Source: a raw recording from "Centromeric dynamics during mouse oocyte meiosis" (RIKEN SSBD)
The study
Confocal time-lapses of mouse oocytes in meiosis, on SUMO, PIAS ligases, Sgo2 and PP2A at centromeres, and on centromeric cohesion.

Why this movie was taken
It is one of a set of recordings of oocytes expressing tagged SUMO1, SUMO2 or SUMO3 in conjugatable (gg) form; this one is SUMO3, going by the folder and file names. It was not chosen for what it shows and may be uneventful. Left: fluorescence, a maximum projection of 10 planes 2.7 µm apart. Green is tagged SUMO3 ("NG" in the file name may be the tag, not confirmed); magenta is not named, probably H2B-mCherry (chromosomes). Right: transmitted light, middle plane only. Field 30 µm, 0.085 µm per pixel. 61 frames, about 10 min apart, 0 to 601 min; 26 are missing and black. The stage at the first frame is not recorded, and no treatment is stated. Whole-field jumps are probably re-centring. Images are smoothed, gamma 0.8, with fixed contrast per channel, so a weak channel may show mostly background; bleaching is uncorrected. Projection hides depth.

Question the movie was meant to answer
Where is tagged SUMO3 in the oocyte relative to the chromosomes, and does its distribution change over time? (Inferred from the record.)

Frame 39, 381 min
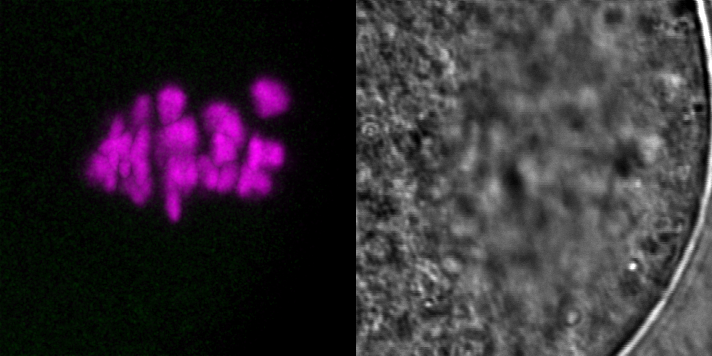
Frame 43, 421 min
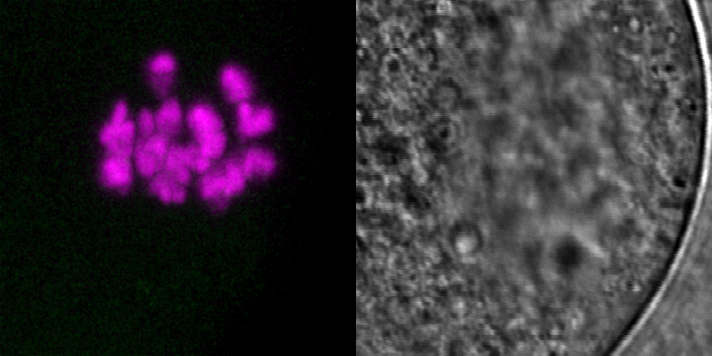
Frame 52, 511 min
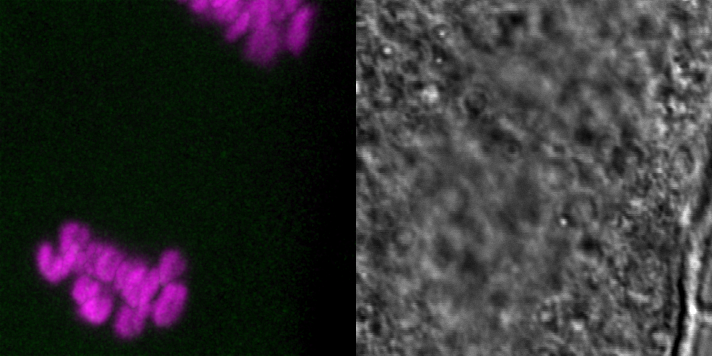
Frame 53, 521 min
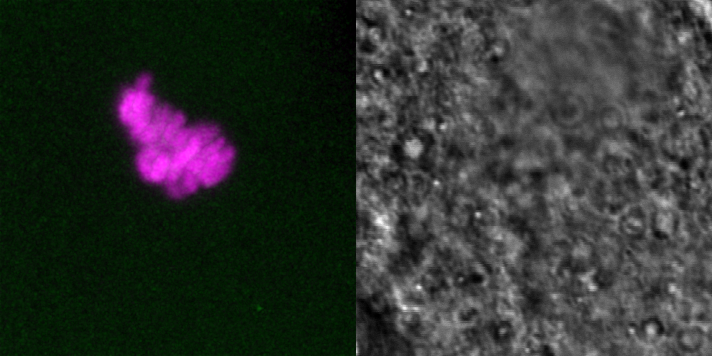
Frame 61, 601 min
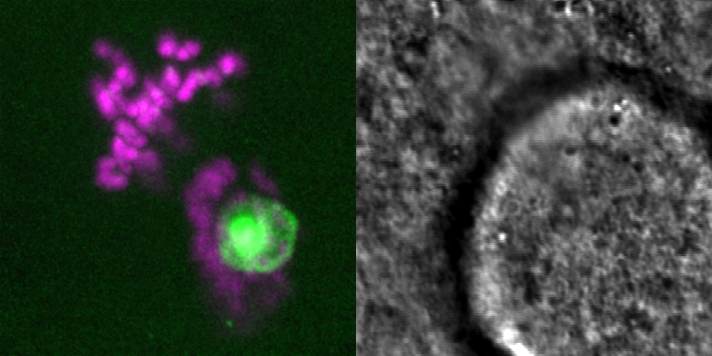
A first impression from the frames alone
A sharp SUMO3 disc with a rim and an off-centre core appears by 601 min, and its position fits neither a midbody nor a nucleus well. Seen: a disc about 6.5 µm wide with a bright rim and a 3 µm core. The core is off-centre, toward the polar body chromatin and the oocyte. The disc was absent over the chromosomes and in the field at 521 min. My notes favoured a midzone or midbody seen face-on. Two features complicate that. In projection the disc lies well inside the polar body outline, and a dim arc of H2B lies between much of it and the oocyte's dyads, so it is not simply between the two sets. The homologues had also parted largely in the image plane at 511 min, so a midzone should look like a bar unless the whole structure has since turned. A nucleus is not clearly favoured either: the disc is sharp while the chromatin is blurred, so they probably lie at different depths. Inference: possibilities are a midbody tilted toward the viewer, a SUMO-rich compartment in the polar body, or a partial nucleus importing SUMO3. The core and shell suggest two distinct SUMO pools. Sister oocytes with a bar or ring between the sets (per my notes) still support the midbody.

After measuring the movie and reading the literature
SUMO3 disc is probably a tilted polar-body midbody
In one mouse egg, a bright SUMO3 disc over the first polar body is most likely the leftover cell-division bridge (midbody) seen nearly end-on, because two sister eggs show an object of the same width, seen from the side, at the expected place.

When a mouse oocyte casts off its first polar body, a midbody remains between the two cells. The disc at 601 min is probably that midbody, coated with tagged SUMO3 and seen nearly end-on. The deciding tests (raw z planes, MKLP1, tubulin, lamin) could not be run, so this is inference from shape and from sister oocytes.

Seen: one nearly round object, 7.15 x 6.62 µm, absent at 511 and 521 min. Its saturated core is 3.2-3.6 µm wide and holds about half the signal. The rim is partial, separate in 15 of 36 directions. It is one frame of one oocyte, and the preceding seven frames are missing.

Both divided SUMO3 sisters show an H2B-free body after anaphase I; in L25 it lies between the two chromosome sets. Its long dimension matches the disc: 6.3-6.5 µm at 20% and 5.3-5.5 at half of peak, against 7.2 and 5.2. Its short dimension is 2.9-4.1 µm, against 6.5. One flattened object in two orientations would explain both. L25's ridge is displaced towards the polar body, and the L21 core towards polar-body chromatin. SUMO1 marks a 5-7 µm body near the egg edge; undivided L23 has none; SUMO2 L10 is unclear.

Several results count against this. None of the five other movies shows a disc with a solid core. Rotating the sisters' side profile reproduces the width and core but not the rim; the SUMO1 body has an outline but is hollow. Polar-body chromatin projects between the dyads and the disc, and homologues parted in the image plane at 511 min; a later tilt would reconcile these but was not recorded. In projection 42% of polar-body H2B signal falls within the disc radius, so a partial nucleus stays possible. Against a nucleus, chromatin is thread-like and less sharp than the disc, and L25 polar-body chromosomes show almost no SUMO enrichment.

The maximum projection did not create the object, but together with saturation it could produce the core-and-surround look and the overlap with the polar body. Two separate SUMO pools are therefore not supported.

SUMO at midbodies is known in dividing cells (PMC7390632), and the mouse oocyte midbody has a ring and cap (PMC10654508). Fixed oocytes were reported to carry SUMO-2/3 only on chromosomes at anaphase I (PMC11496499). What remains is tagged SUMO at this midbody in mouse oocytes, possibly already in the unread source figures.

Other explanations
1. Partial nucleus in the polar body importing SUMO3: about 10%. For: round, sharp edge, partial rim, solid inclusion, 42% of polar-body H2B signal projects within its radius. Against: chromatin looks thread-like; in L25 polar-body chromosomes stay condensed, with green only 0 to 0.007 above surround; size matches the sisters' junction body.
2. SUMO-rich compartment or aggregate inside the polar body: about 8%. For: in projection it lies inside the polar-body outline, beyond the chromatin. Against: none seen in the polar body of L25; size match. The single transmitted-light plane gives no depth.
3. Debris or artefact: about 2%. Against: a like-sized body recurs in three oocytes, rising from weak to bright over frames (L20 56-63, L25 49-57).
4. Two distinct SUMO pools: unsupported. One curved structure seen end-on, plus saturation, can give a core and a surround; separate pools cannot be tested here.

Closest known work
PMC10654508 (opened), nearest for the structure: mouse oocyte midbody with an MKLP1/RACGAP1 ring plus a cap bulging to the polar body in early telophase I, remnant kept between egg and polar body. Same place and a bulge in the same direction. Differs: no SUMO passage returned; the cap is gone by late telophase.
PMC7390632 (opened), nearest for SUMO: states that SUMO accumulates at the midbody during cytokinesis (citing Fu 2005, Nie and Boddy 2016, Pelisch 2017). Differs: human cultured cells, about KIF4A.
PMC11496499 (opened): fixed mouse oocytes, endogenous SUMO-2/3 only on chromosomes at anaphase I; no telophase stage listed. Here tagged SUMO3 at a later stage.
PMC9194678 (opened): SUMO around meiotic chromosomes and core-shell PML bodies in oocyte nuclei; no midbody SUMO in passages read.
PMC4616058 (opened): SENP3 and SUMO-2/3 conjugates in mouse oocytes; no midbody SUMO in passages read.
PMC8206635 (opened): review; SUMO1-linked cytokinesis, centromeric SUMO2/3; no midbody image described.
PMC6679583 (abstract only): SUMO and the anaphase central spindle in C. elegans oocytes.
Left as new: tagged SUMO3 and SUMO1 at the mouse oocyte midbody in live movies, unless the unread source paper reports it.

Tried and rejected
Revolving the sisters' side view to predict the end-on view: width and broad core match, rim does not. Chromatin 'concentric' with the disc, in my first draft: withdrawn, offset is 1.8-2.9 µm and 8 of 12 sectors. Chromatin 'mostly outside' the disc: withdrawn, 42% of the red signal is within its radius. Comparing brightness across oocytes: contrast is set per movie. Red inside the disc as proof of enclosed chromatin: bleed-through and projection possible. Kinetics in L21: frames missing. L25 frames 60-62 as loss: object leaves the field. L5 frames 57-60 as true loss: focus change not excluded. SUMO2 L10: cut by the field edge. A further search was refused.

